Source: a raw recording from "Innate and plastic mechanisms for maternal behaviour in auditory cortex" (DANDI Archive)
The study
Isolated mouse pups emit ultrasonic distress calls, and virgin females can learn to retrieve them while co-housed with a mother and litter. The authors imaged calcium in excitatory or inhibitory neurons of female auditory cortex during tones, pup calls and tempo-morphed calls, asking how much sensitivity to calls is innate and how experience and oxytocin shape it.

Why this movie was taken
It is one of many recordings made to measure cell responses to calls with different inter-syllable intervals; it was not chosen for its content and may be uneventful. Mouse NV65 (C57BL/6), a virgin co-housed while slowed pup calls were played, was imaged in vivo 24 h after she first retrieved pups. Tempo-morphed pup calls were played; sound times are not stored. One grey two-photon panel shows a calcium indicator (type not recorded) in excitatory neurons; a cell brightens as calcium rises with firing. The excerpt (raw frames 934-1167 of 2020) has 228 frames, about 0.26 s apart, 0 to 58.11 s. A 7-frame running mean (1.8 s) and 1.3 px smoothing blur fast or fine changes; remaining flickering grain is photon noise. Contrast is fixed; motion and bleaching are uncorrected. Enlarged 1.5-fold; scale unrecorded; possibly rotated or mirrored.

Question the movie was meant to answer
Do excitatory cells in this field change brightness while morphed pup calls are played, and if so which cells, when and for how long?

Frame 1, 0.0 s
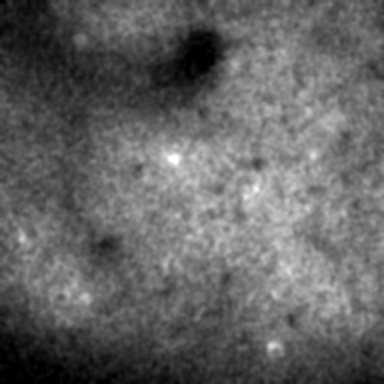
Excitatory neurons of a virgin female's auditory cortex lie here within a felt of their own dendrites and axons, the neuropil, whose pooled indicator signal gives most of the diffuse glow. The large dark gap and its shadowed extension are probably a blood vessel, since blood holds no indicator and absorbs light; the smaller dark spots could be capillaries or unlabelled cell bodies. When sound-driven input, relayed through the thalamus and local circuits, makes a neuron spike, voltage-gated channels admit calcium. The indicator brightens within a fraction of a second, then fades as pumps and exchangers clear the calcium. The experiment asks which cells respond to pup calls with altered syllable spacing, after this female heard slowed calls during co-housing and began retrieving pups.

At this moment only a few compact structures stand clear of the neuropil. The brightest is a small spot near the middle of the field, and a cell near the lower edge shows a partial bright ring, as expected if the indicator fills cytoplasm but stays out of the nucleus. Either could be firing or could simply hold more indicator; one frame cannot separate these. The field looks like a sparsely active baseline, and only later rises and falls can identify activity.

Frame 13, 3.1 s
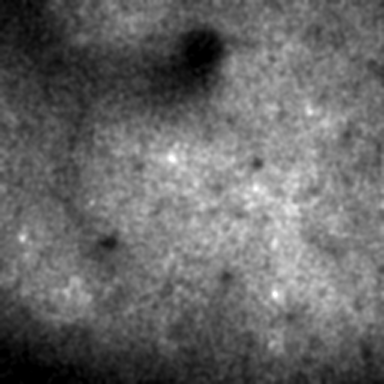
The excitatory neuron with the partial ring near the lower edge is probably clearing calcium after a burst of spikes that began before the excerpt. Its contrast against the surround falls by half within about 2.6 s and then stays low, which argues against a fixed excess of indicator. That pace suits pumps and exchangers restoring resting calcium, though the running mean stretches it. A small spot to the right of the dark, capillary-like spot dims over the same first 1.5 s, so it may be a second structure clearing an earlier load.

Two small spots then become active close together. One just above the lower-edge cell steps up at about 2.6 s, and one in the upper right rises from about 3.1 s; they are small enough to be processes or the edges of cell bodies. The neuropil brightens with them, by about 5–6% from its level at 1 s, and it does so across nearly the whole field, as expected if many axons and dendrites take in calcium together. The field stays in register, so this is probably a pooled wave of input. Without sound times, neither it nor the spots can be assigned to a call.

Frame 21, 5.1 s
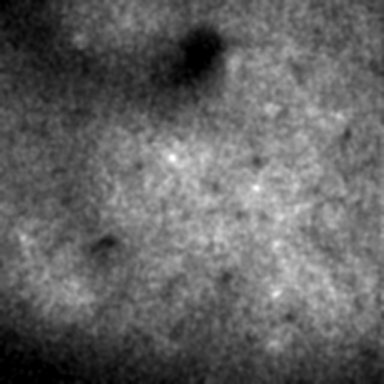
The cortical network finishes a brief, shared rise in activity and settles back. The neuropil peaks near 3.6 s, about 6% above its low level, and has returned most of the way by 5.1 s. Nearly every part of the field takes part, which suggests pooled synaptic and axonal calcium, perhaps from a sound or from a change in brain state. In visual cortex, such neuropil fluctuations are shared over at least 200 micrometres and depend on brain state [PMC5519560].

The small spot at upper right peaks at about 4.1 s and fades by 4.9 s. The spot above the lower-edge cell peaks at the same time, drops by 4.6 s and keeps a weaker glow. Short calcium events in two processes or cell edges, fed by common input, would explain this. The abrupt up and down steps lie about one averaging window apart, so the underlying events could be much briefer than they look. The tissue keeps its position, and the small dark spots vary no more than the photon grain, so drift has little support. The lower-edge neuron remains near rest.

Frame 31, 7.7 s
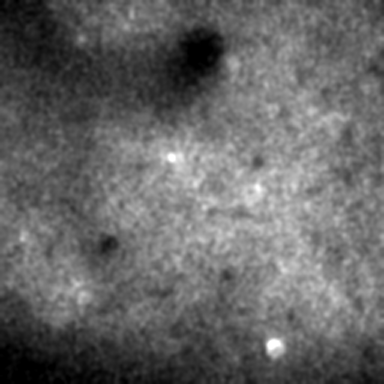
The excitatory neuron near the lower edge has very probably fired a burst, the first steep rise of a cell body in the excerpt. It stays faint until about 6.7 s, strengthens by 7.2 s, then jumps by 7.7 s to become the brightest cell in the field, its cell body now standing out as a compact disc. Calcium entering through voltage-gated channels during closely spaced spikes would produce this steep rise, which the running mean makes look slower and may begin too early. The dark spot just above keeps its place and shape and the whole field stays in register through the jump, so movement of the tissue is an unlikely cause.

The spot above this cell loses its remaining glow by about 6.1 s, completing its own brief event. A faint ring beside the spot right of mid-field is too close to the photon grain to call a second responder. The neuropil rises only slightly, by about 2–3%, so this burst is largely one cell's own and activity looks sparse. Whether a call or spontaneous firing drove it is unknown.

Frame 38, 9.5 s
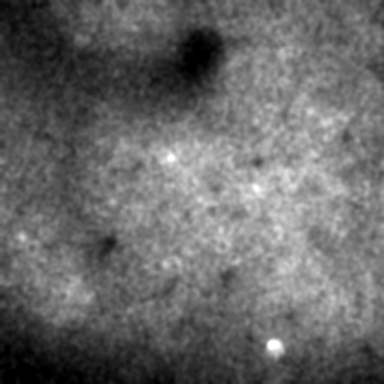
The lower-edge excitatory neuron holds high calcium for more than a second, then starts to clear it. Its cell body is filled and brightest from about 7.9 to 9.0 s, and by 9.5 s the lower rim has dimmed while the upper part stays bright. Firing probably continued briefly after the first burst, or one burst is decaying slowly through pumps, exchangers and the indicator's own unbinding; the running mean and clipped brightness hide which. This strengthens the reading of a real transient.

The neuropil now begins a second shared rise. It climbs first toward the right side of the field, from about 8 s, where it gains nearly 10% by 9.5 s, and the upper right joins just before that time. Pooled synaptic and axonal calcium is the likely source, because the field keeps its position and the rise is uneven across the tissue, unlike a simple change in illumination. It starts after the lower-edge neuron's burst, so the two are not simply the same event. Only that one cell body clearly participates so far.

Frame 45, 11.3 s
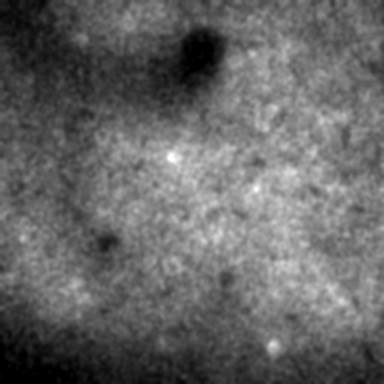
The lower-edge excitatory neuron is now clearing the calcium from its burst. Its cell body is clearly dimmer by 10.2 s, has lost about half its peak contrast by 10.8 s and is weaker still at 11.3 s, yet remains a compact disc in the same place. With the steep rise near 7.7 s, this slower decay completes the expected shape of a calcium transient: firing has probably stopped or slowed, while extrusion and the slow release of calcium from the indicator set the fade.

Meanwhile the wider network is active. The neuropil stands about 7–8% above its low level from 9.7 to 10.8 s, most strongly on the right. A second cell probably joins it in the upper right: an open, U-shaped rim, resembling cytoplasm around an indicator-poor nucleus, emerges by 9.7 s, is clearest from 10.2 to 11.0 s and then softens. A patch just right of the capillary-like spot brightens with it. Their shared timing with the neuropil suggests common input. The tissue does not move sideways, but the peak is short, so a momentary depth shift cannot be excluded.

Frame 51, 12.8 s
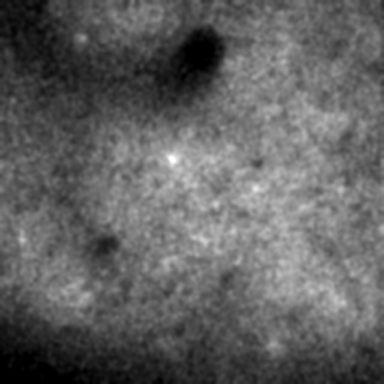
The lower-edge excitatory neuron has brought its calcium almost back to rest. Its cell body dims gradually through 12.0 s, weakens further by 12.3 s, and is only a faint patch at 12.8 s, about five seconds after the steep rise. No second burst interrupts the fall, so this looks like one isolated activity episode. Such a long tail probably reflects slow clearance or some continued sparse firing, and the running mean adds a little.

The rest of the network quietens too. The U-shaped rim in the upper right is gone by about 11.8 s, and the neuropil falls from its raised level to one of its lowest values by 12.8 s. The rim and the neuropil therefore rose and fell together, which fits a cell sharing in a brief wave of input better than a chance passage through focus, although a short depth shift remains possible. The mid-field spot persists without a clear transient.

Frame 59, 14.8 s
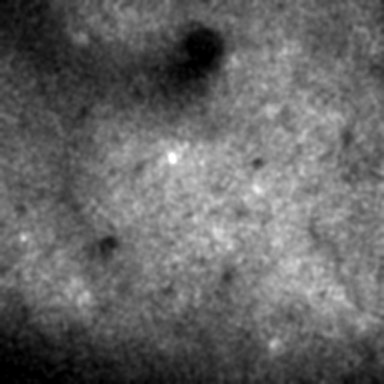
The excitatory population passes through a quiet trough, and then its shared activity begins to recover. The neuropil is at its lowest near 13.1 s and gains about 4% by 14.6 s across the field, as pooled synaptic and axonal calcium starts to build. The mid-field spot looks a little fuller from about 13.8 s, and a spot near the left edge returns as a compact point by 14.6 s. Both changes are close to the photon grain, so neither can be called firing in a particular process.

The lower-edge neuron's site keeps only a small patch, slightly brighter and more compact by 13.8–14.8 s. That is far weaker than its earlier filled cell body, so a second burst is not supported, though a few spikes or the brighter surrounding neuropil could account for it. The tissue shifts sideways only by a trace near 13.8 s, too little to explain the field-wide gain. That neuron's single episode remains the strongest cellular activity so far.

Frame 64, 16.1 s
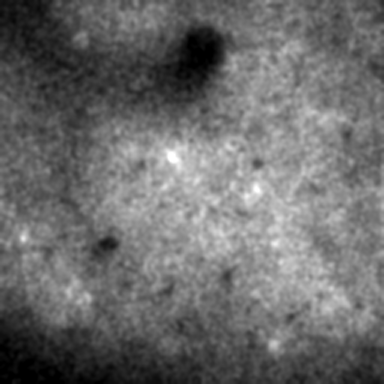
The cortical network takes part in another shared rise, the strongest so far. The neuropil, which began climbing near 13 s, is about 10% brighter by 16.1 s, and almost every part of the field joins, most strongly in the centre. Pooled calcium in many axons and dendrites would do this; the cause could be sound-driven input or a change in brain state. The tissue stays in register throughout, so sideways movement does not explain it, although a small change of depth cannot be ruled out from one plane.

The excitatory cell right of mid-field brightens with the neuropil. Its spot strengthens from about 15.6 s, and a faint partial ring lies on the spot's lower-left side by 15.9–16.1 s. A few spikes could brighten the cytoplasm around a dark nucleus, but its gain is small and may be mostly the shared neuropil signal within and around it. The lower-edge neuron stays a small, weak patch, so it does not burst with the population.

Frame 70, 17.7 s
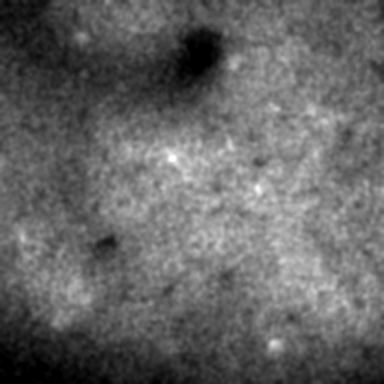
The shared rise in the neuropil peaks and subsides. It is highest near 16.4 s and has lost most of its gain by 17.7 s, so pooled synaptic and axonal calcium is probably being cleared as the common input ends. The excitatory cell right of mid-field, the mid-field spot and the left-edge spot dim over the same second. Because the tissue holds its position and the fall spans the whole field, a drop in shared activity explains this more simply than several structures leaving focus together. The weak rise in the cell right of mid-field therefore never separates into a transient of its own.

Against that general dimming, the lower-edge neuron's patch becomes slightly larger and brighter from about 17.2 s. It may be taking in calcium from a few spikes, far short of its earlier burst. That this cell rises while the population falls shows again that it does not simply follow the neuropil.

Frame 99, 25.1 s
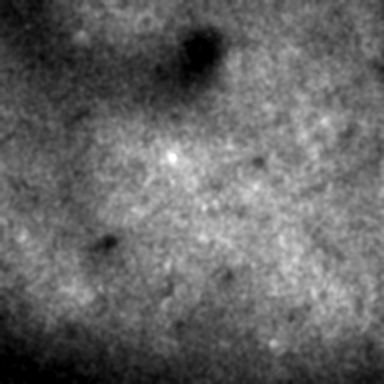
The lower-edge excitatory neuron probably keeps firing a few spikes at a time before returning toward rest. Its patch persists from 17.7 s, weakens around 20 s, is a stronger, compact disc at 21.5–22.5 s, then dims by 23.8 s to a small point at 25.1 s. This stays well below the 7.7 s burst.

As it dims, two structures in the upper right become active. A rounded spot right of the capillary-like spot, the one that dimmed at the very start, strengthens from about 22.5 s, holds from 23.3 to 24.6 s and weakens by 25.1 s. A neighbour above it also rises at about 23–24.5 s. Modest calcium entry from a few spikes is likely, since both last longer than a single averaged flash and the tissue moves sideways by less than a pixel of its earlier place. The cell right of mid-field loses its sharp spot after about 19 s and becomes a softer patch, which may be no more than the end of the earlier shared rise. The neuropil gains about 4–5% from 23 s, a weak and drawn-out rise.

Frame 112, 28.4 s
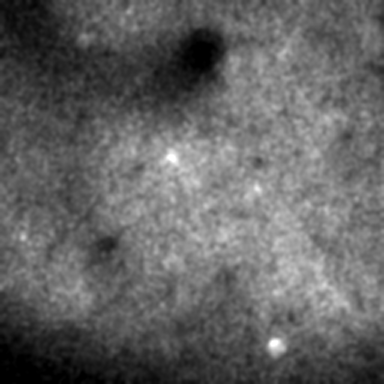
The lower-edge excitatory neuron is very probably firing a second burst. It stays a small point near rest through 27.1 s, a faint ring of cytoplasm appears by 27.4 s, and the cell body then fills and brightens steeply through 27.9 to 28.4 s, when it rivals the mid-field spot as the brightest structure. Calcium is still climbing, so spiking probably continues. The rise resembles that of the first burst, about 20 s earlier, which shows that this cell can be repeatedly driven; two events cannot tell a repeated call from spontaneous firing. The field stays in register, so movement is an unlikely cause.

The spot right of the capillary-like spot is active again just beforehand. It recovers from 25.1 s, is a clear small ring or disc at 26.4–27.4 s and fades from 27.9 s as the lower-edge neuron rises. Some calcium entry is probable, in a cell or thick process whose timing differs from the lower-edge cell's. The neuropil does not rise with the burst; it falls slightly, so the burst belongs to one cell rather than the population.

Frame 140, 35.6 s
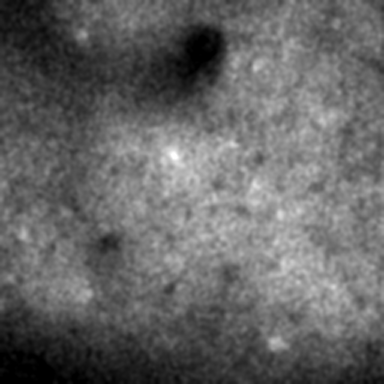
The lower-edge excitatory neuron fires in two bouts rather than one. Its cell body peaks near 28.9 s and loses most of its gain by 30.5 s, as pumps and exchangers remove the calcium. It then brightens again from about 31 s to a second, smaller peak at 31.7–32.5 s, when it is once more a compact disc. A fresh group of spikes is the likely cause, since the tissue keeps its position and the neuropil stays at a low level through both bouts. The second load clears by about 34.5 s, leaving a weak patch.

From 34.5 s the tissue itself moves, sliding sideways by a little over a tenth of this cell's width by 35.6 s, so some change of depth is likely too. The lower-edge patch looks irregular at this point, an arc begins to show to the right of the mid-field spot, and a ring beside the vessel and a thin mid-field process appear. Calcium entry could contribute to the arc, but movement may have revealed these structures. The cell right of mid-field shows no clear transient.

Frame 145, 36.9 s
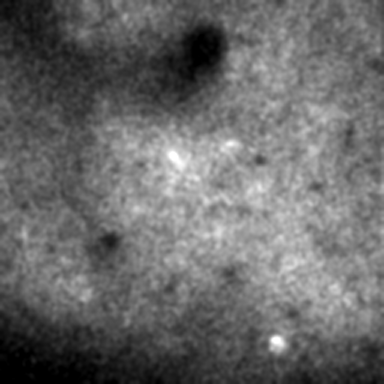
The lower-edge excitatory neuron is probably firing again, in a new episode about 8 s after its second burst began. Its patch brightens from 35.6 s, fills into a compact disc by 36.1–36.4 s and stays bright through 36.9 s, as renewed calcium entry would produce. A second structure rises with it: the arc to the right of the mid-field spot, probably the rim of another excitatory cell, strengthens steadily from about 35 s to become one of the clearer features by 36.9 s. The neuropil also climbs, by about 7% since 34.5 s, so the wider network may be sharing the same input.

This activity coincides with real tissue movement. The field is displaced sideways by about a fifth of the lower-edge cell's width at 36.1–36.9 s, and some change of depth probably comes with it. That could exaggerate the cell's recovery, lengthen the mid-field spot into a short tail and help bring the arc into view. These rises are therefore less secure than the earlier bursts until they outlast the movement.

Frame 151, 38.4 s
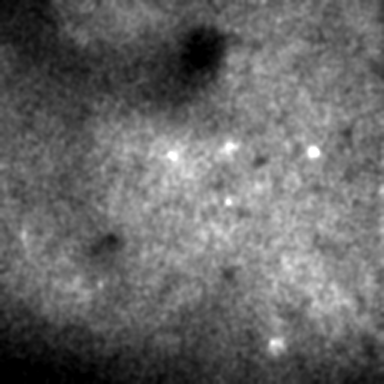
Several excitatory structures are active together as the neuropil reaches a peak. To the right of the capillary-like spot, the small cell or thick process that showed weakly before brightens steeply from 36.9 s to a compact disc by 37.6–37.9 s and still holds at 38.4 s, as expected when spikes let calcium in faster than pumps remove it. The arc beside the mid-field spot fills into a bright, irregular cell-sized body, strongest near 38.1 s. A smaller point in the central neuropil, probably a dendrite or axonal swelling, rises from about 37 s to a peak at 38.4 s. The neuropil itself is about 10% above its low level at 37.6 s, across almost the whole field, then falls. Shared input, from a sound or a change in brain state, would link them; sound times are missing.

The tissue is still displaced, though moving back, so refocusing may add to these rises. However, the right-hand disc and the arc are probably real cells, since both also brighten in another recording of this field. The lower-edge neuron dims from about 37.6 s, so its firing has eased.

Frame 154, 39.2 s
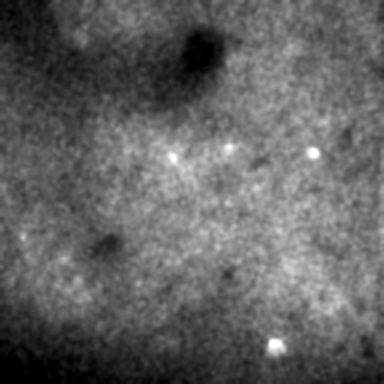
The lower-edge excitatory neuron is probably firing again, loading calcium onto what remains from its last episode. Its cell body, reduced to an uneven patch by 38.1–38.4 s, brightens steadily through 38.7 and 38.9 s and is a full, bright disc by 39.2 s. The surrounding neuropil falls over the same second, back to its low level, so this cell rises against the population. Its activity since 35.6 s may be a longer spell of irregular bursting with a short pause, although the tissue is returning to its earlier position at the same time, which could deepen the apparent pause.

The disc to the right stays bright while the tissue settles, now about as long as the running mean could stretch one flash, so sustained calcium entry is becoming more likely. The arc beside the mid-field spot has begun to dim, and the small central point loses half its brightness by 39.2 s. Both fade as the movement ends and the neuropil falls, so calcium clearance and refocusing are hard to separate for them.

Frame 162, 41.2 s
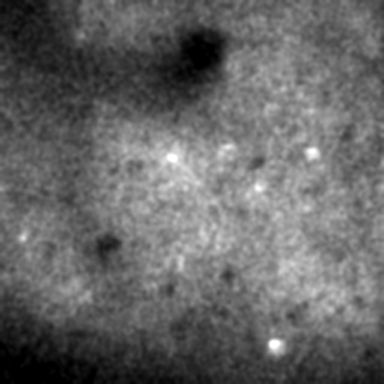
The lower-edge excitatory neuron reaches its highest calcium of this spell and then begins to clear it. The cell body is brightest from about 39.4 to 40.4 s, then loses some of its clipped core and overall contrast by 41.2 s, though it is still a bright disc. Spiking probably offset extrusion for about a second and has since slowed.

The second responder, right of the capillary-like spot, keeps its calcium raised. Its disc dims by about a sixth between 39.2 and 39.7 s, then holds that level through 41.2 s. The tissue is now back in its earlier position and still, and the disc has stayed bright for more than three seconds, so a real transient with continued firing is likely. The arc beside the mid-field spot also keeps roughly half its peak after the movement ends, which supports a third active cell, whereas the small central point is gone by 39.7 s. The cell right of mid-field regains its spot from about 39.9 s, perhaps with a little calcium, as the neuropil recovers slightly from a low point.

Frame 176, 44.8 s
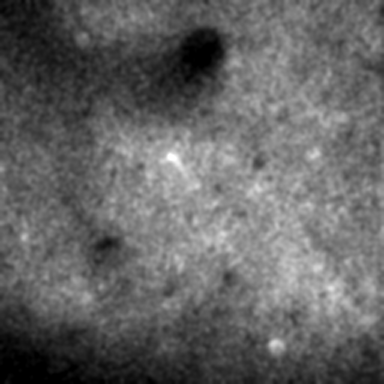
The lower-edge excitatory neuron keeps clearing the calcium from its prolonged spell of bursting. Its cell body dims gradually, with a slight shoulder near 42 s, to about half of its peak contrast by 44.8 s, when it is a much weaker but still rounded disc. Spiking has probably slowed, and the shoulder may mark a few late spikes, leaving extrusion and indicator unbinding to set the fall.

The second responder, right of the capillary-like spot, is still bright at 41.5 s, fades steeply by 42.5 s and then levels off, remaining as a faint rounded patch through 44.8 s. The arc beside the mid-field spot disappears over the same second. Calcium clearance fits both, since the tissue keeps its position. Their nearly shared offset suggests that the input driving them ended together, while the lower-edge cell followed its own slower course.

A thin process, probably a dendrite or axon, leaves the mid-field spot as a faint tail that weakens near 43 s and is distinct again by 44.8 s. Its changes are close to the photon grain, so calcium entry is unproven. The neuropil gains only about 4%, near 42 s.

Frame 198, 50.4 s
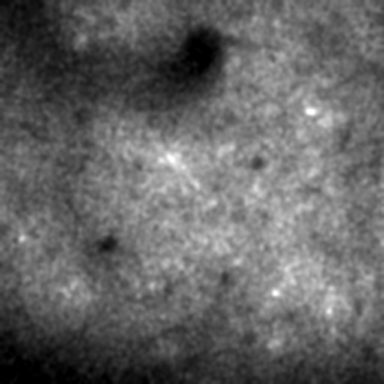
The lower-edge excitatory neuron completes its clearance and returns close to rest. Its disc becomes a small patch by 45.8–46.6 s and is faint and irregular by 50.4 s, so spiking has largely stopped after the prolonged spell. The second responder, right of the capillary-like spot, holds a weak glow until about 46.3 s and is lost by 47.4 s, which fits its remaining calcium clearing; a faint rise at 49.2–50 s may be a few spikes. The neuropil rises by about 5% near 47.8 s and settles.

Three small points then brighten one after another: one at lower right from about 48.4 s, a very bright one at upper right that steps up at 49.7 s, and one above the lower-edge cell from about 49.9 s. Their size suggests processes or axonal swellings taking in calcium. The last two lie where spots brightened together near 3–4 s, so a shared input or one neuron's branches may drive the pair; a repeated small depth shift is the other possibility. The mid-field tail is weak near 47.6 s and clear again by 49.9 s, while the tissue keeps its position.

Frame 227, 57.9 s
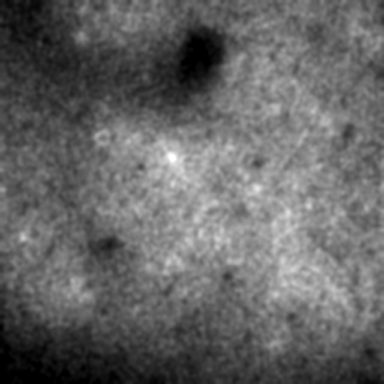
The excitatory population ends the excerpt mostly quiet, with brief events in small processes and no new large burst. The very bright upper-right point fades sharply by 51.7 s while a neighbour just beside it rises from about 50.4 s to a peak near 52 s, then dims through 53.0–53.8 s. Sequential calcium entry in axonal swellings, dendrites or small cell edges could do this; the neighbour also brightened near 24 s, so it can be active more than once. The points at lower right and above the lower-edge cell are gone by about 51.2 and 52 s. Such short events may be calcium transients or small depth shifts, and the running mean sets their apparent length.

The lower-edge neuron forms a modest rounded patch around 52.5–54 s and fades by 57.9 s, perhaps after a few spikes, far below its earlier bursts. A small ring below the vessel's shadow emerges by 57.9 s where one showed near 43–44 s, probably another dim cell body. Across the excerpt the lower-edge neuron is the most active cell, while the disc right of the capillary-like spot and the arc beside the mid-field spot each gave one strong event; without sound times, none can be tied to calls.

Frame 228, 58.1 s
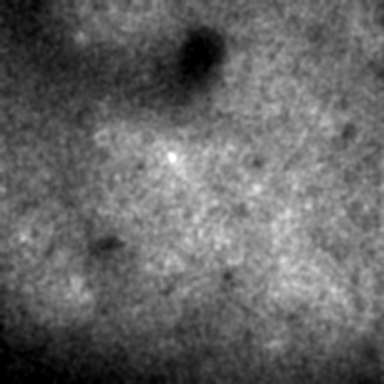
The excitatory neurons did not visibly change their firing in this last quarter-second. The lower-edge neuron remains a small, weak patch, so its calcium is close to rest and no new burst is starting as the excerpt ends. The mid-field spot and the spot right of mid-field keep their brightness, and the neuropil shows no shared rise.

The small ring below the vessel's shadow and the thin process at upper right look slightly softer, but this is no more than the flicker between neighbouring frames, and consecutive running means share most of their data, so neither counts as a calcium change. The mid-field spot has stayed bright throughout without a clear rise and decay, which suggests a structure that holds much indicator or constantly raised calcium rather than one responding to individual calls.

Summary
Auditory-cortex excitatory neurons fire when sound-driven or spontaneous input depolarises them; calcium enters during spikes, the indicator brightens, and extrusion returns it to rest. Here strong firing was limited to a few cells, over a neuropil that rose and fell as a whole. The lower-edge neuron, partly bright at 0 s, very probably burst near 7.2–7.7 s and cleared most of its calcium by 12.8 s. After weaker fluctuations around 17–24 s, it burst again at 27.4–28.9 s, with a smaller second bout at 31–32.5 s. It rose again at 35.6 s, dipped near 38 s, peaked at 39.4–40.4 s and then cleared gradually, nearing rest by about 46–48 s. A small disc right of the capillary-like spot, weakly active around 23–27 s, rose at 37–38 s, held until 41.5 s and faded steeply by 42.5 s. An arc beside the mid-field spot, probably a third cell, rose from 35 s, peaked at 38.1 s and was gone by about 42.5 s. The neuropil rose by about 6–10% across nearly the whole field near 3.6, 10, 16.4 and 37.6 s. The tissue moved clearly only at about 34.5–39.4 s; elsewhere small spots and dark marks mostly flickered with photon grain.

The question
This movie answers the question partly. Brightness does change. The lower-edge neuron is above half of its peak rise at about 7.4–10.4, 27.9–29.8, 31.4–32.8 and 36.1–43 s (with a dip near 38 s); the disc is so for about 5 s (37.2–42.2 s) and the arc for about 4 s (36–40 s). In another recording of this field with morphed calls, the same three structures also brighten, so they are probably real, repeatedly active cells. The 11.3, 25.1, 39.2 and 58.1 s frames show the first cell decaying, near rest, strongly active and faint again. The shared neuropil rises are a second, population-level change. Whether morphed calls drove any of this is not answered, because sound times are missing. Movement at 34.5–39.4 s makes onsets there less secure, and small depth changes could still hide or mimic weak responses.

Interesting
1. The neuropil rises nearly everywhere at once, while the lower-edge neuron does not follow it: it stays quiet at 16.4 s and bursts at 28 s when the neuropil is falling. The first three rises are about 6–7 s apart but none follows near 23 or 29 s at similar size. They could be call-evoked input or changes in brain state; in visual cortex, neuropil fluctuations span at least 200 micrometres and depend on state [PMC5519560]. The rises are clear, their cause is not. Sound times with pupil or running records would separate these.

2. The lower-edge neuron looks like a partial ring at 0 s but a filled disc when strongly active, as at 39.2 s. Calcium may reach indicator inside the nucleus, or glow from cytoplasm above and below may fill the centre. The change is clear, its cause uncertain. A nuclear marker with fast volumetric imaging would separate these.

3. Three cells, a central point and the neuropil are active together at 35–40 s, the same moment as the only clear tissue movement. The animal may have moved, with movement or arousal driving activity, or displacement may have exaggerated the rises; chance overlap is also possible. The disc and arc outlast the movement, which favours real firing. Confidence in a link is low from one event; motion-corrected repeats with movement recording would test it.

